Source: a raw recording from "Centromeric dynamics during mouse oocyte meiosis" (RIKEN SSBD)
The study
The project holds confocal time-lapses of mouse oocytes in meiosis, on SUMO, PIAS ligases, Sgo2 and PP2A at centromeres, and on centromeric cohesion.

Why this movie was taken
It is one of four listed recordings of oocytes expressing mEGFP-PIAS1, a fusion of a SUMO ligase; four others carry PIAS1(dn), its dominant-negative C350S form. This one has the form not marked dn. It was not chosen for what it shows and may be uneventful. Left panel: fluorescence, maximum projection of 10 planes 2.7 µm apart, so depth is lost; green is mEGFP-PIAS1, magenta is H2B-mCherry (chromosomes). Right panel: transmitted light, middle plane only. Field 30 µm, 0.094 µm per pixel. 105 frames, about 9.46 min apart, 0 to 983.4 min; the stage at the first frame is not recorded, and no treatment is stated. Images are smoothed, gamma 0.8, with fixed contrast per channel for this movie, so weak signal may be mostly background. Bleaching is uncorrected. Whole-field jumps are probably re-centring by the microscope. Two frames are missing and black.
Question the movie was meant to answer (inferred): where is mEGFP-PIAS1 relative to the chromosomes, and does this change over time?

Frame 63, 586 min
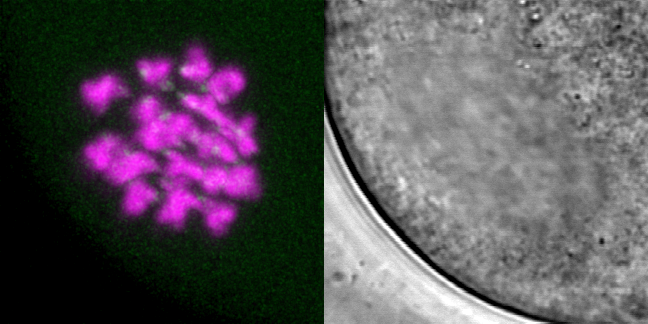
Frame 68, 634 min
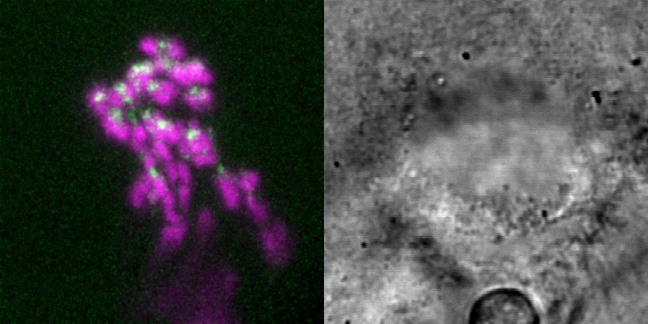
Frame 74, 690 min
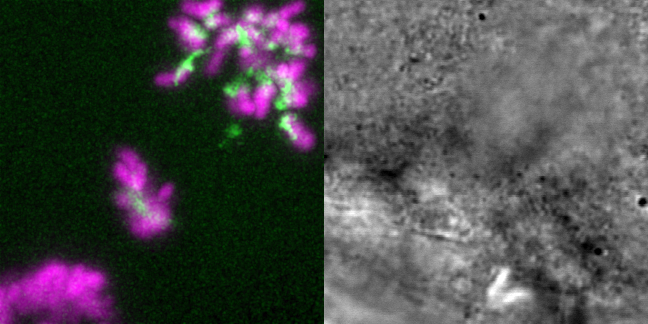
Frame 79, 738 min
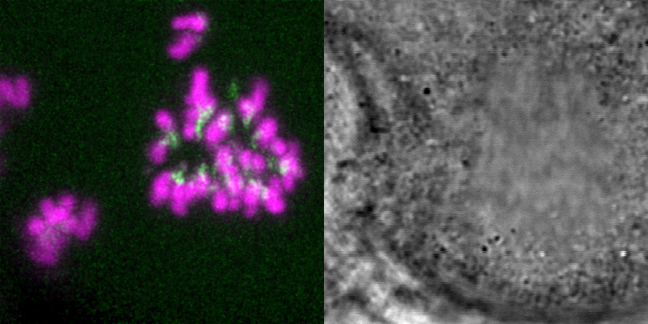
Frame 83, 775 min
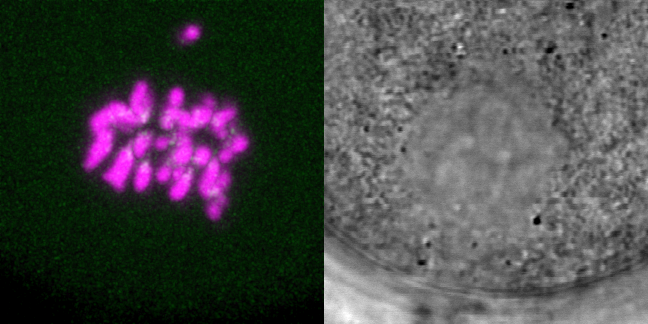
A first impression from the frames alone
PIAS1 fills a compacting H2B-poor zone where a midzone or midbody would lie. Frames: from 643 min mEGFP-PIAS1 forms a smooth patch between the laggards. It narrows through 671 min to a thin arc at 690 min, and a faint remnant remains at 700 min. Its texture is even, unlike the punctate chromosomal foci. Earlier comparison, recorded in the summary, found a chromosome-free patch between sets in two other PIAS1 oocytes. Inference: PIAS1 may be recruited to the anaphase central spindle, where chromosomal passenger proteins, which include known SUMO targets, relocate. This is distinct from the threads in shape and position.

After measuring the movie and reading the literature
PIAS1 appears at the oocyte division plane
In three of three mouse eggs seen dividing, a tagged SUMO ligase (PIAS1) gathered in a patch between the two parting chromosome sets, near where the cell pinches in two, and in each the patch narrowed; what it binds there was not tested.

When a mouse oocyte finishes meiosis I, it pinches off a polar body across the middle of its spindle. The finding asks whether PIAS1, studied here at centromeres, also goes to that middle. The tests that would prove it, a midzone or tubulin marker and mEGFP alone, are absent from this dataset and could not be run.

What is seen: in 3 of 3 wild-type oocytes with a visible anaphase, mEGFP-PIAS1 forms a patch between the parting chromosome sets, starting about 20-40 min after separation. In the main oocyte it rises from 2.4 to 8.1 times cytoplasm by frame 73 and shrinks from 16.6 um2 (frame 70) to 2.4 um2 (frame 76). The reader's wording needs narrowing. Only frames 70-71 are H2B-poor; frame 69 and frames 73-79 overlap chromosomes and correlate positively with H2B. The patch also outlasts frame 76.

So the main oocyte, with its laggards, cannot show a DNA-free site. L3 and L9 can: 2 of 3 oocytes have the patch with essentially no H2B. In L3 a diffuse zone becomes a 7.1 by 1.9 um bar near a furrow, but only two frames catch it. In L9 it is weaker, 2.1-2.8 times cytoplasm, lies near the new membrane and narrows over six frames. A detector without hand-drawn boxes recovered both. Projection could create the late overlap with DNA in the main movie, or alter apparent width and position, and smoothing could even the texture; neither makes an H2B-free patch.

The best reading is the central spindle condensing into a midbody. Its location is well supported; microtubule identity is inferred. Specific recruitment is about as likely as not, because an overexpressed fusion could be trapped there.

The ligase-dead form does not decide this. No anaphase patch was found in 0 of 2 C350S oocytes, that is, none had one, though sharp added patches of L9 contrast were recovered in 58 of 60 trials; at 1.5 times cytoplasm only 6 of 60 were. The midzone may lie outside the slices or field. And in L21 a green body without H2B sits at the oocyte/polar-body contact at frames 87-104, against a need for ligase activity.

In print, the nematode PIAS orthologue GEI-17 reaches the oocyte midzone in anaphase. In mouse, Aurora-B occupies that midzone without SUMO-2/3, a caution against inferring conjugation. What is left as new is mouse PIAS1 there, later and condensing. I found no such report, but the source paper was not readable. I judge it a reproducible, modestly interesting case of a known kind.

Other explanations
1. Passive trapping or stickiness of an overexpressed fusion in the dense midzone/midbody (about 30%): not excluded, since no mEGFP-alone movie exists. Ratios of 5-8 in L3 and main are high for passive trapping; 2.1-2.8 in L9 is not. The L21 C350S body (frames 87-104, ratio 2.6-5.5, z about 4-5) fits trapping or activity-independent binding.
2. PIAS1 on lagging DNA or centromeres: excluded as the sole source in L3 and L9 (H2B about 1), not excluded for most frames of the main movie; about 7% overall.
3. PIAS1 threads stripped from bivalents and swept to the furrow (about 8%): threads coexist in the main movie; none are seen feeding the patch in L3 or L9.
4. Autofluorescent debris (about 3%): no red signal and similar timing in three oocytes; more plausible for the late L21 body.
5. Loss in C350S because ligase activity is needed: cannot tell. Spike-in: L9-like patches (ratio 2.6) were recovered 30/30 in L21 and 28/30 in L20; at 2.1, 30/30 and 24/30; at 1.5, 5/30 and 1/30. The added patches were sharp-edged and placed anywhere in cytoplasm, so this overstates sensitivity. The midzone may be outside the slices, L21 frames 56 and 66 are missing, and L20 re-centres off the midzone after 54.

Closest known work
Nearest, PMC5222697 (opened at passages): in C. elegans oocytes endogenous GFP-tagged GEI-17, the PIAS orthologue, moves from the midbivalent to the spindle midzone in anaphase and fades by late anaphase. Same: PIAS-family ligase between parting oocyte chromosomes. Different: nematode, comes from a metaphase ring, fades. Left as new: the same place for tagged PIAS1 in 3 mouse oocytes, later and condensing to a small body.
PMC6679583 (opened at passages): SUMO and GEI-17 peak between segregating chromosomes in early anaphase and are needed for BUB-1 there. Different species, earlier timing.
PMC11496499 (opened at passages): in mouse oocytes Aurora-B sits in the anaphase I midzone without SUMO-2/3 colocalising. This counts against a simple 'SUMO-2/3 is made at the midzone' reading.
PMC10654508 (abstract only): mouse meiotic midbodies carry a cap; the cup shape in main frames 70-71 is only a lead.
PMC10979585 and PMC5171826 (abstracts only): KIFC3 and Kif2a move to the midbody in mouse telophase I, so such relocation is common.

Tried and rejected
Bleed-through from H2B-mCherry (rejected: H2B about 1 in L3 and L9 patches). Lagging-DNA origin (rejected for L3 and L9 only). C350S as proof that activity is needed (rejected: midzone may be out of the slices, late L21 body). Detector hits near cell edges in L21, one in L14 and one in L20 were not counted as patches; in L21 the detector marked several late places, so that body rests on images and hand-drawn boxes. L9's return to brightness at 74-80 was not read as re-accumulation, because focus changes with re-centring. Tiny hits at L9 frame 75 and L21 frame 87 (0.1 um2) carry no weight. Searches for PIAS1 or SUMO at mammalian midzones or midbodies gave no report of PIAS1 there.

